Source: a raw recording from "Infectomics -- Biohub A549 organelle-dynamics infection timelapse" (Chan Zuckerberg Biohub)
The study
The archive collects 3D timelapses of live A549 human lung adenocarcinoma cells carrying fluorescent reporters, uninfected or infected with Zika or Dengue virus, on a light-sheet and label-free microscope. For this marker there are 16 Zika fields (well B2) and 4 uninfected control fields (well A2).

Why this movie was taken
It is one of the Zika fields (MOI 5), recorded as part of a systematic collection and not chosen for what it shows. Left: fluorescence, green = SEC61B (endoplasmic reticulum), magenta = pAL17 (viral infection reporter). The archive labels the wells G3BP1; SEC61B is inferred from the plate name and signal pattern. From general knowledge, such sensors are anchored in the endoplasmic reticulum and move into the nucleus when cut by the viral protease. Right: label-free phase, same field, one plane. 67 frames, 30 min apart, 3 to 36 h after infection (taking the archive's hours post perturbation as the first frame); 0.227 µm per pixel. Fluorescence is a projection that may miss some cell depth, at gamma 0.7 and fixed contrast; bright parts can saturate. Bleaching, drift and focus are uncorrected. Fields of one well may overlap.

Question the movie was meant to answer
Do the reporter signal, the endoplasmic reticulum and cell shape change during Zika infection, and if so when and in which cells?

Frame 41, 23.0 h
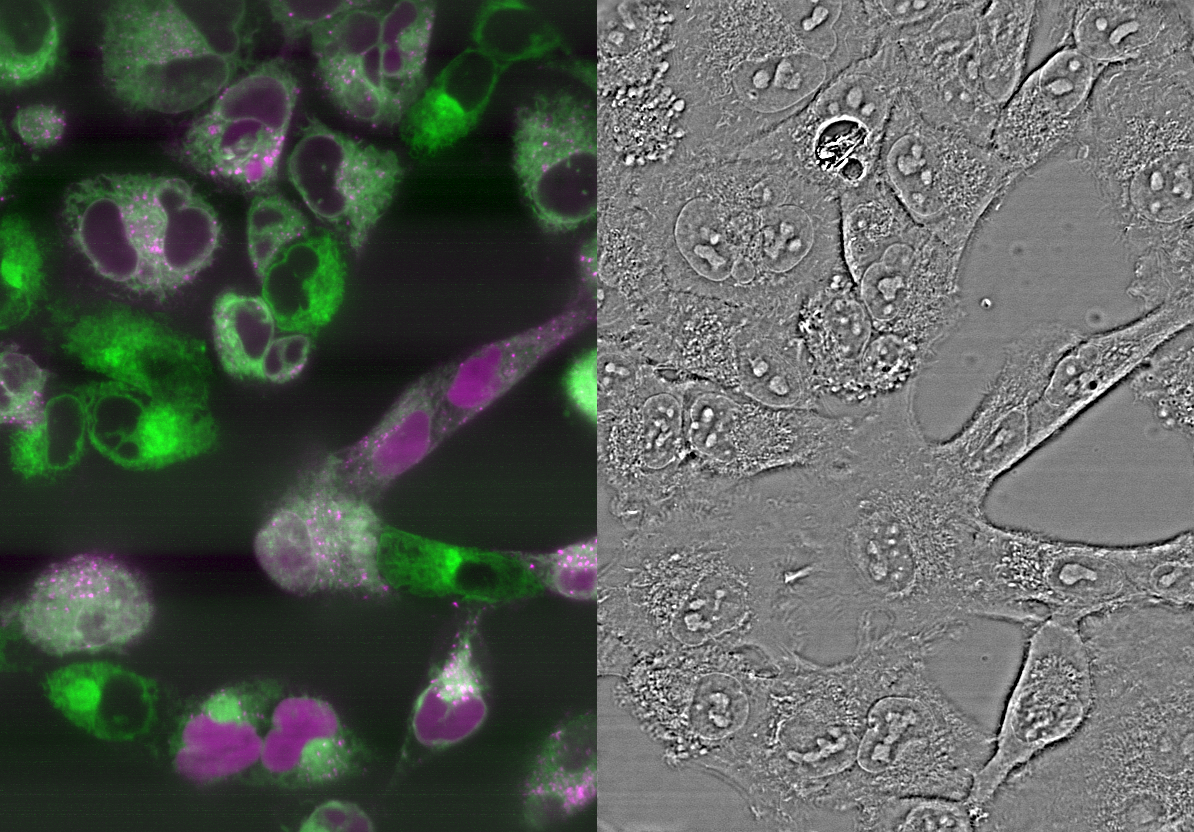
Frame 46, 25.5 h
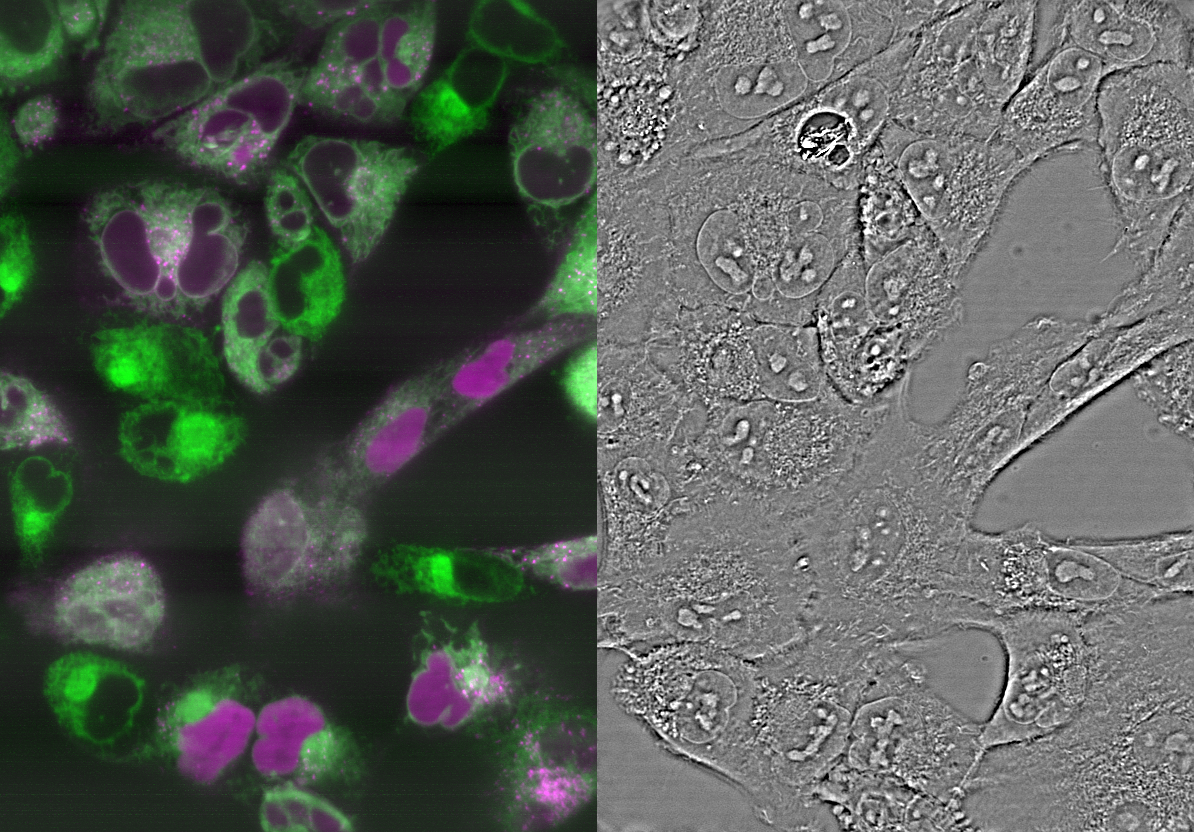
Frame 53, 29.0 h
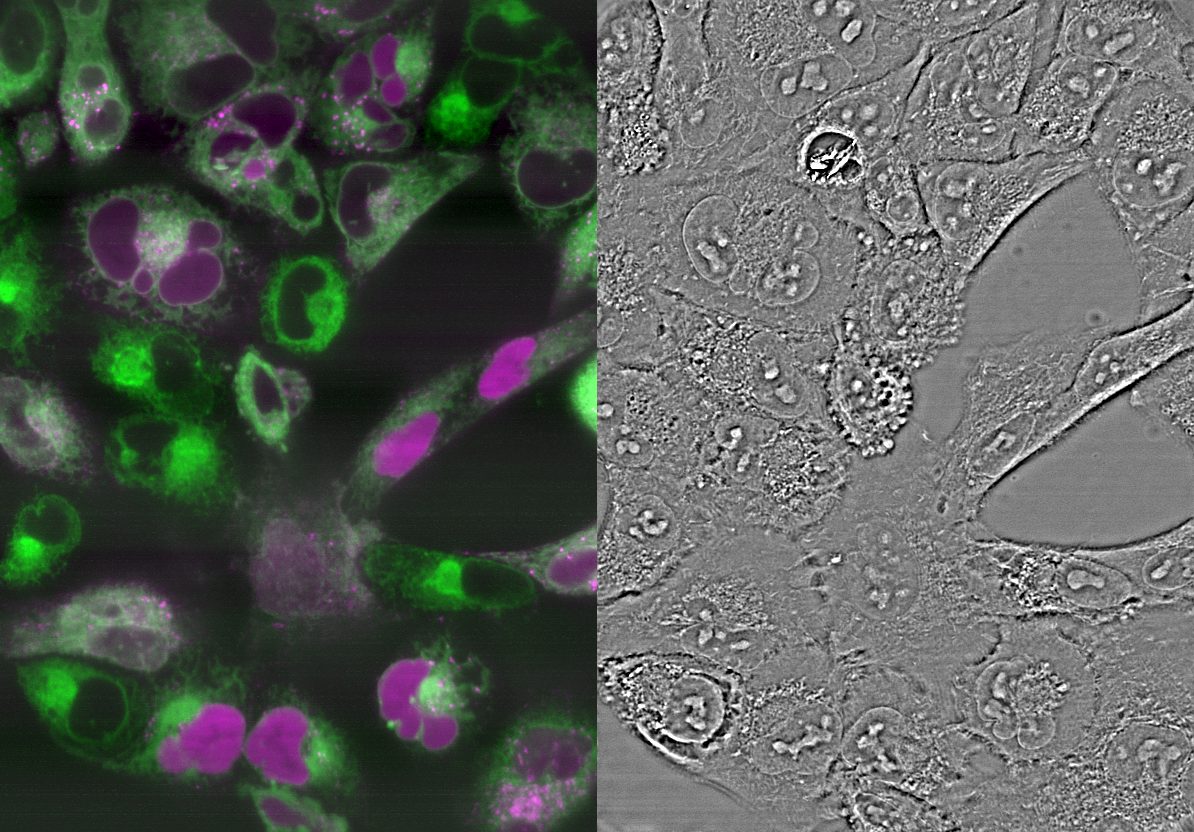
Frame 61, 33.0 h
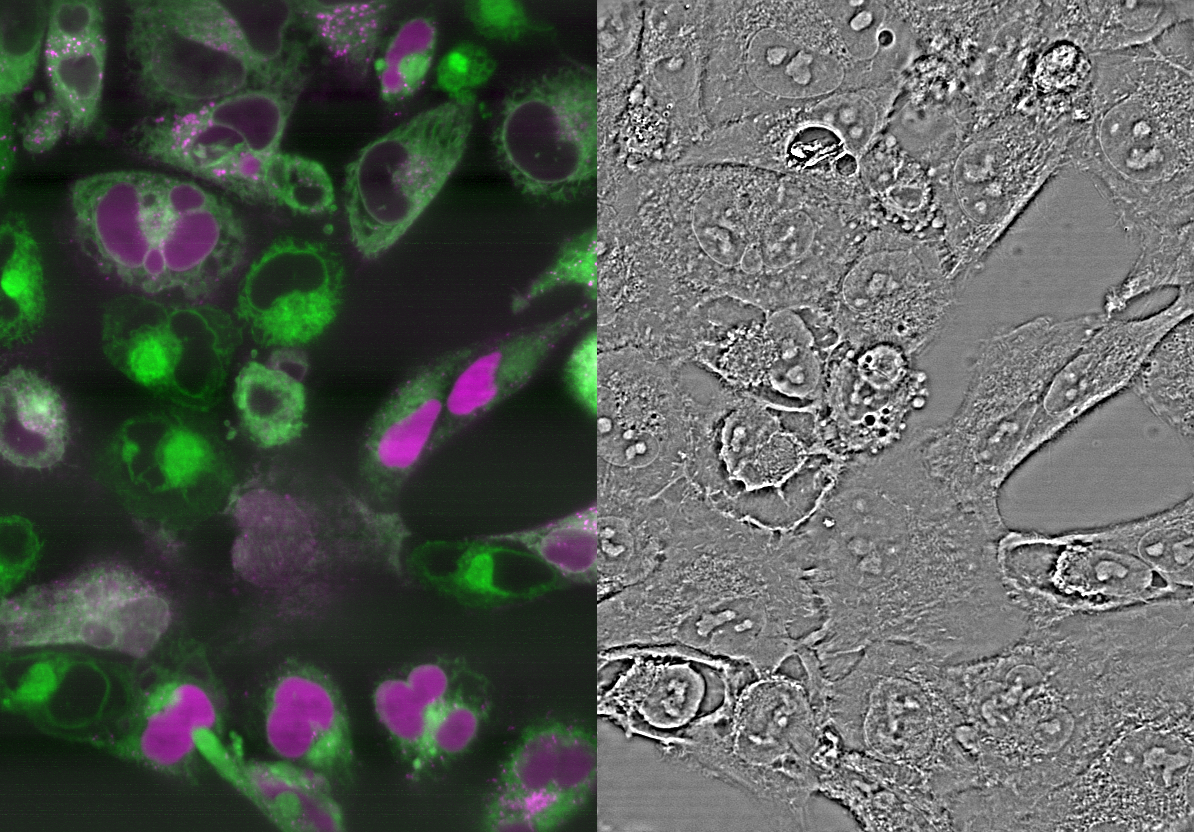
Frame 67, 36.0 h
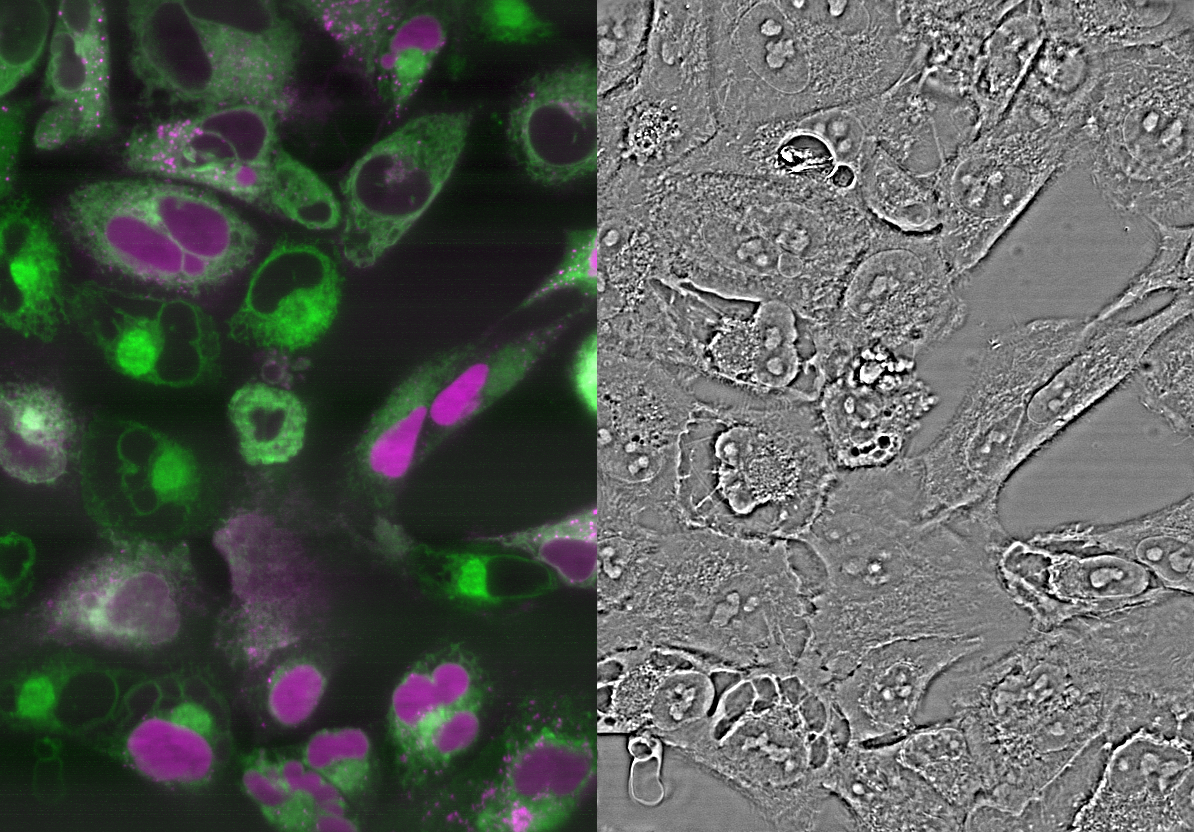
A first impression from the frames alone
A lobe holding the extra nuclear compartments appears to part from the main nucleus, then shrinks and loses SEC61B. Seen: until about 25.5 h this cell has one large nuclear profile and a partitioned cluster within one outline. From 26.5-28 h the cluster sits beside the cell as a paler body with its own outline. It then moves to the far side, shrinks and is a tiny dim ring by 35-36 h, while the main cell keeps a SEC61B shell around one space. The notes call this injury or vacuolation and do not follow the cluster. Inference: the cell may be shedding or digesting a micronucleated lobe. The crescent could also have been two unequal cells from a multipolar division that only later separated, the smaller one dying. Either outcome would remove missegregated chromatin from a surviving cell.

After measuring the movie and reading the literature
Small sister cell dies; shedding not supported
In one cell of one movie, what looked like a lobe with extra small nuclei being shed is more likely a small two-nucleus sister cell, left beside its neighbour by a bad division, that pales over 18 hours and breaks up.

What is missing comes first: no 3D stack, DNA, membrane or caspase marker is available, so complete separation, chromatin content and mode of death are untested. This is one event.

The first reader proposed that a cell parted with a micronucleated lobe at 25-28 h, which shrank and lost SEC61B. The pale body, its movement and its SEC61B loss are real; late shedding is not supported.

A cell rounds at 6.5 h and stays round until 11.5 h. Phase then shows blebbing masses, three in one frame (12.5 h) and two at 13-15 h. The upper product becomes a binucleate daughter. The lower is mostly outside the fluorescence projection until 16 h. In the first clear frame, 16.5 h, a curved rim and outline notch divide it into a crescent with one nucleus and a smaller body with two compartments. Two of six profiles, at 18.0 and 18.5 h, show two SEC61B ridges flanking a trough with a magenta dip. The 19.0 h profile shows no clear trough, 16.5 h lacks the magenta dip, and two later ones cross nuclei. Phase shows a closed outline at 18-19 h, about seven hours before the claimed separation.

SEC61B in the body relative to the main cell falls from 0.82 at 16.5 h to 0.56 at 20.5 h, 0.38 at 25.5 h and 0.26 at 36 h, with reversals (0.67 at 21.5 h, 0.60 at 31.5 h); relative magenta has no trend. Field brightness is steady. In an uninfected binucleate cell two patches agreed within 12% in 4 of 5 frames. The body shrinks from about 10-11 to 8 µm and at 36 h breaks into phase-bright fragments.

Best reading: an unequal, possibly three-way division left a small sister beside its neighbour, and it declined and broke up (75%). Could processing have made this? The projection can make two touching cells look like one, and so could have created the apparent 'one outline' and late parting; it can also hide a bridge or a thin enclosing sheet. Thickness affects the SEC61B ratio. It would not create the fragments at 36 h.

The event recurred in 0 of 4 other movies sampled. Small daughters with lobed nuclei survive in an uninfected field, and a Zika cell keeps its micronuclear cluster. Nothing links this event to Zika: neither cell shows clear nuclear reporter signal.

The record has no paper. Micronucleus extrusion is rare or absent in live HeLa cells, unequal multipolar divisions are well described, and multipolar spindles are reported in Zika-infected HeLa and CHME-5 cells. The finding is ordinary.

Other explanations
1) Late shedding of a lobe from one cell at 25-28 h: about 7%. For: joined outer contour until then, ratio still 0.67 at 21.5 h. Against: rim, trough and closed phase outline 7-9 h earlier.
2) Incomplete cytokinesis with a bridge, cut or lost early: about 12%. Not excluded by a projection.
3) Sister engulfed and digested (entosis): about 5%. For: rounded body, crescent-shaped neighbour, slow loss of signal, refractile granules. Against: no SEC61B-positive cytoplasm is seen enclosing it; its free side faces outward; it breaks up beside the neighbour. A thin host sheet cannot be excluded: phase blebs lie outside the body in some frames.
4) Vacuolation, or an unrelated cell moving in: about 1%. The body is followed continuously from 16.5 h.
Cause of the bad mitosis (virus, light, line background) is untested. No clear nuclear reporter signal is seen in the main cell or body, and multinucleate cells also occur in both uninfected fields.

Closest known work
Nearest opened: PMC7502055 (passages read): HeLa H2B-GFP micronuclei followed live; most persist, degradation and extrusion rare or never. Same question; differs in cell, treatment and DNA marker.
PMC2289843 (passages read): multipolar cancer mitoses split chromosomes unequally among daughters. Same supposed kind of division; no ER, no virus.
PMC6721694 (passages read): live imaging of multipolar division, cytokinesis failure, fusion and apoptosis of polyploid cancer cells.
PMC5303270 (passages read): Zika gives supernumerary centriolar foci and multipolar spindles in HeLa and CHME-5, not RPE-1; expects aneuploid daughters to die; immunofluorescence, not A549.
Abstract only: PMC6422193, PMC3071733, PMC5505699 (mitotic entosis), PMC5180086, PMC9093132, PMC10620154 (light prolongs mitosis).
Left as new: only the SEC61B time course of one such cell.

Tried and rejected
Green/magenta ratio as a test of shared cytoplasm: in an uninfected binucleate cell SEC61B of two patches agreed in 4 of 5 frames (0.88-0.97; 0.63 in one with a patch at the cell edge), but green/magenta differed up to threefold; so that ratio is not used. In the event itself the body's ratio was above the main cell's at 16.5-17 h (2.17 vs 1.90, 1.89 vs 1.52) and below it from 18 h. Four of six profiles did not give a clear double-rim gap. Bleaching, saturation and repeated frames rejected. Size was read by eye, not segmented. No profile was run across a known single-cell boundary as a control.

